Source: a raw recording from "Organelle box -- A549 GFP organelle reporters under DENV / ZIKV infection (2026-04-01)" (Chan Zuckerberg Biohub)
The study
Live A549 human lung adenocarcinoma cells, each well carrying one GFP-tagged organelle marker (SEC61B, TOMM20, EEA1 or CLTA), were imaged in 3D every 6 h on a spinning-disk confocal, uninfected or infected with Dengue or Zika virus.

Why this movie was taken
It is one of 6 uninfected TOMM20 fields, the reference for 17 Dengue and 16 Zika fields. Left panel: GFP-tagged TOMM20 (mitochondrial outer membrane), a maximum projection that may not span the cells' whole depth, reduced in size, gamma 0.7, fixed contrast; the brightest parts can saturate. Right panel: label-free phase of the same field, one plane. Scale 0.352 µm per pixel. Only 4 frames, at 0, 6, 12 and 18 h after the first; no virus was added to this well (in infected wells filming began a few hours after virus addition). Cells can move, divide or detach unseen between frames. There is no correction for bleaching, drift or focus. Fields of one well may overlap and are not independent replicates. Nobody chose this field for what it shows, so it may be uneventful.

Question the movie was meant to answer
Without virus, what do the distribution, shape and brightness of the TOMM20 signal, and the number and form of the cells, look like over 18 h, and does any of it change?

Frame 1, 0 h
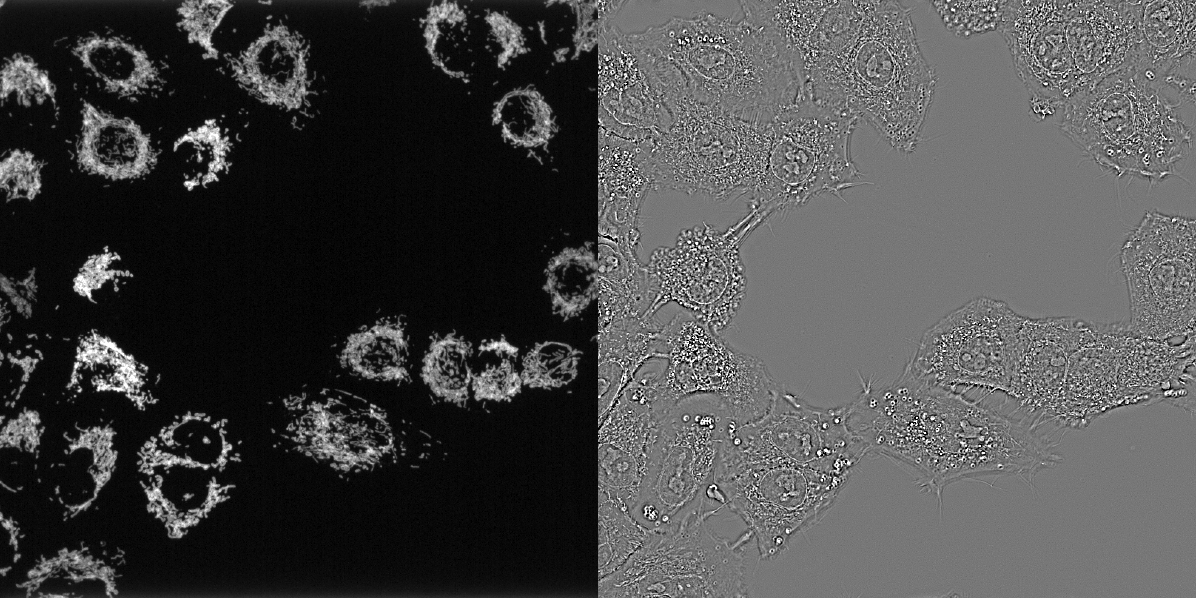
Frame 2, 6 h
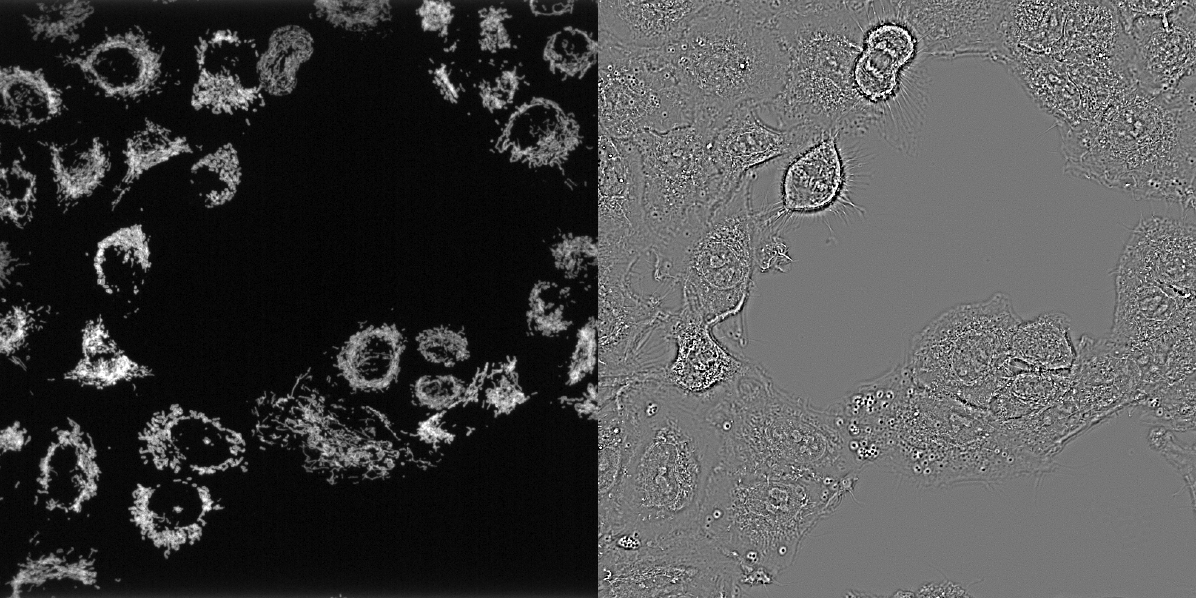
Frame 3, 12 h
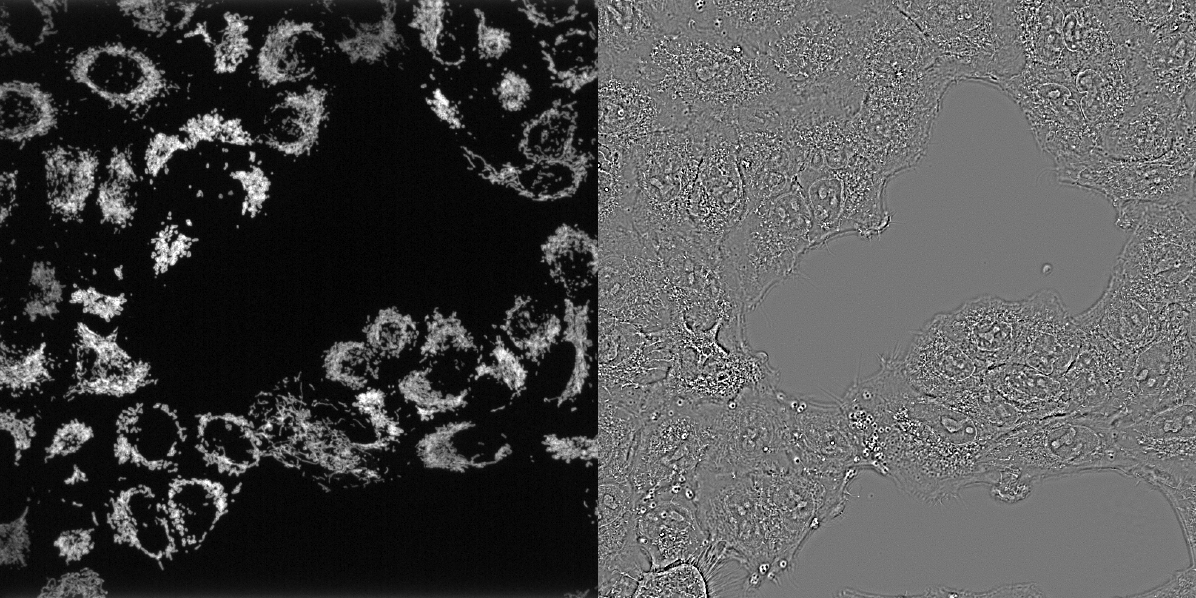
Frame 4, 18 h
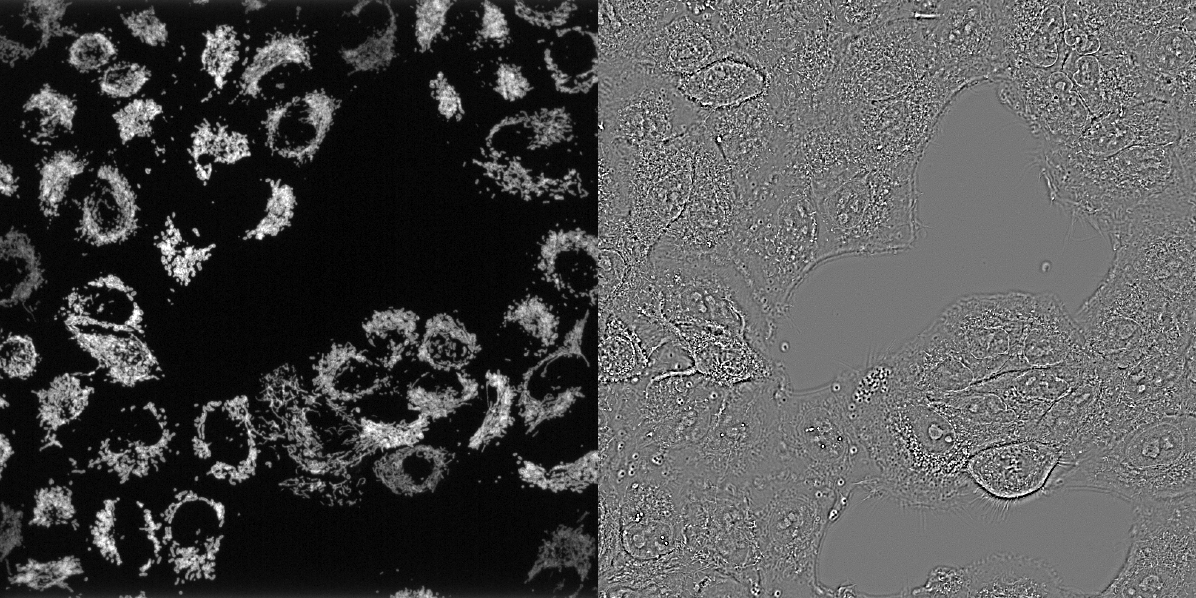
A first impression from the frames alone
Short, hollow mitochondria may be passed on through division and become coarser within a local group of cells. Seen: at 0 h a margin cell holds a crescent of short, bright, partly ring-shaped mitochondria. At 6 h the probable same cell is metaphase-like and still granular. At 12 h both probable daughters hold coarse, hollow grains, and at 18 h the form persists in that neighbourhood. A second founder below it also had bright, short mitochondria at 0 h, and similar clumps lie near its position later. Ring-network cells a cell diameter away do not convert. Known: ring or swollen mitochondria often accompany depolarisation, oxidative stress or altered fusion. Inference: a heritable state such as low fusion, mtDNA damage or high transgene dose fits better than stress across the field, because neighbours keep filaments. Six-hour gaps leave lineage uncertain, and a local margin effect is possible.

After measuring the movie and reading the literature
Bright, stubby mitochondria before and after one division
One uninfected lung cancer cell with bright, short mitochondria probably divided into two similarly bright cells, but one uncertain pair, with coarsening that did not clearly last and hollowness too fine to measure at this pixel size, cannot show that the form is inherited.

The decisive tests cannot be run here: continuous lineage, single z-planes, membrane potential and mtDNA. The one that could be run, whether presumed sisters are more alike than equally distant patches, did not support inheritance of shape.

The starting picture is right. At 0 h a margin cell holds a crescent of short, bright mitochondria; at 6 h a rounded cell with retraction fibres stands close by, its mitochondria still granular; at 12 and 18 h two flat neighbouring cells carry clumps. Division is probable, but no clear metaphase plate is visible, frames are 6 h apart, and another margin cell lies close enough to own one clump.

Brightness is the steadiest feature: p91 in the founder, p95-98 in the daughters. The pair is closer in brightness than 92-93% of pairs at similar distance, short of a 5% threshold. In coarse texture it is less alike than most (82% and 91% of pairs are as alike or more so).

Coarsening is weak. Seven grains near the daughters are wider than the rest at 12 h (uncorrected p=0.046); four at 18 h are not. The second founder is ambiguous. The lower margin cell stays a thin mesh. The upper one fits the description too, and patches at its successive positions climb from p58 to p95-98 in thickness, which goes against my reading.

Hollowness is undecided. The core test finds real rings elsewhere in the dataset and flags 1 of 11 grains near the daughters, but misses most simulated hollow grains of the daughters' width. The maximum projection matters: in dense clumps, overlapping solid rods make as many dark centres, so ring-like spots could come from projection and the reduced image size alone. The bright short form itself is not explained that way.

Similar bright, clumped cells are seen in 5 of 5 other movies opened, infected or not. No lineage was tracked in them, so nothing is claimed there about inheritance.

The record has no paper. The nearest I opened, PMC7993880, describes A549 cells in ordinary culture with strikingly mixed mitochondrial form and swollen Tom20-outlined organelles. Mitotic fragmentation and uneven sharing of mitochondria at division are also known. What is left as new is only the untested idea that the form runs in lineages.

I commit to ordinary heterogeneity, about 65%. A heritable state, slow post-mitotic recovery or a margin effect are not separated by this movie, and cause is untested. Interest is low: the form is known, and inheritance rests on 1 uncertain pair.

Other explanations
1. Heritable low-fusion, mtDNA or high-dose state, about 10%. For: daughters both bright and clumped. Against: 1 uncertain pair, no measure passes 5% in the sister test, coarse fraction discordant. No potential dye, mtDNA or OPA1 data.
2. Post-mitotic fragmentation not yet reversed, about 12%. For: 12 h lies within 6 h of the rounded stage; width excess not found at 18 h. Against: short grains already at 0 h.
3. Local margin effect or stress, about 10%. For: upper margin cell's patches rise to p95-98 in thickness; texture is autocorrelated in some frames, though split cells inflate this. Against: the lower margin cell stays thin.
4. Swollen A549 mitochondria (mito-bulbs) in these cells, about 3%. They exist in this line, but grains this narrow cannot be tested for a lumen here.

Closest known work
Nearest: PMC7993880 (passages opened): A549 cells in ordinary culture often contain swollen, Tom20-outlined mitochondria, stable at least four hours, with marked heterogeneity. Same: cell line, outer-membrane marker, no treatment. Differs: super-resolution, bulbs with clustered nucleoids; passages read do not follow inheritance through division. Left as new: only the untested idea that the form runs in lineages.
PMC8595210 (passages opened): review; mitochondria fragment for mitosis and rebuild, and stay fragmented for a window in some progenitors. Differs: the founder here was short-grained beforehand.
PMC3001896 (passages opened): mitochondrial mass varies and segregates unevenly to sisters. Differs: mass, not shape.
PMC5762872 (passages opened): CCCP gives globular or ring-like mitochondria in MEFs and HeLa cells. Differs: no drug here.
PMC8301041 (passages opened): Tom20 gradients within Vero cells form soon after division. Differs: within cells, not between.

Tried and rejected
Whole-frame thickness, coarse fraction and grain width: no consistent rise with time; median isolated-grain length falls from 7.0 to 5.7 px in main and also falls in the other five movies. Thickness correlates with brightness (rho 0.28), so its ranks are not independent of label level. Autocorrelation width: p13-p69 in founder and daughters, uninformative. Dark-centre count as hollowness: solid and hollow rods overlap. My first version said no hollow isolated grain was detected; a check found flagged grains, 1 near the daughters. First synthetic hollow grains were too large; realistic sizes are mostly missed. Width-window null: 6.3% of 746 overlapping windows (main included) reach 3.69 px, but none in main at 12 h, so it does not recover the daughters' own grains and is not counted as evidence. Neighbour autocorrelation is inflated by split cells. Patches are watershed pieces, not segmented cells. Frame 2 of other2 excluded as globally dim. Only 5 of 9 other movies opened.

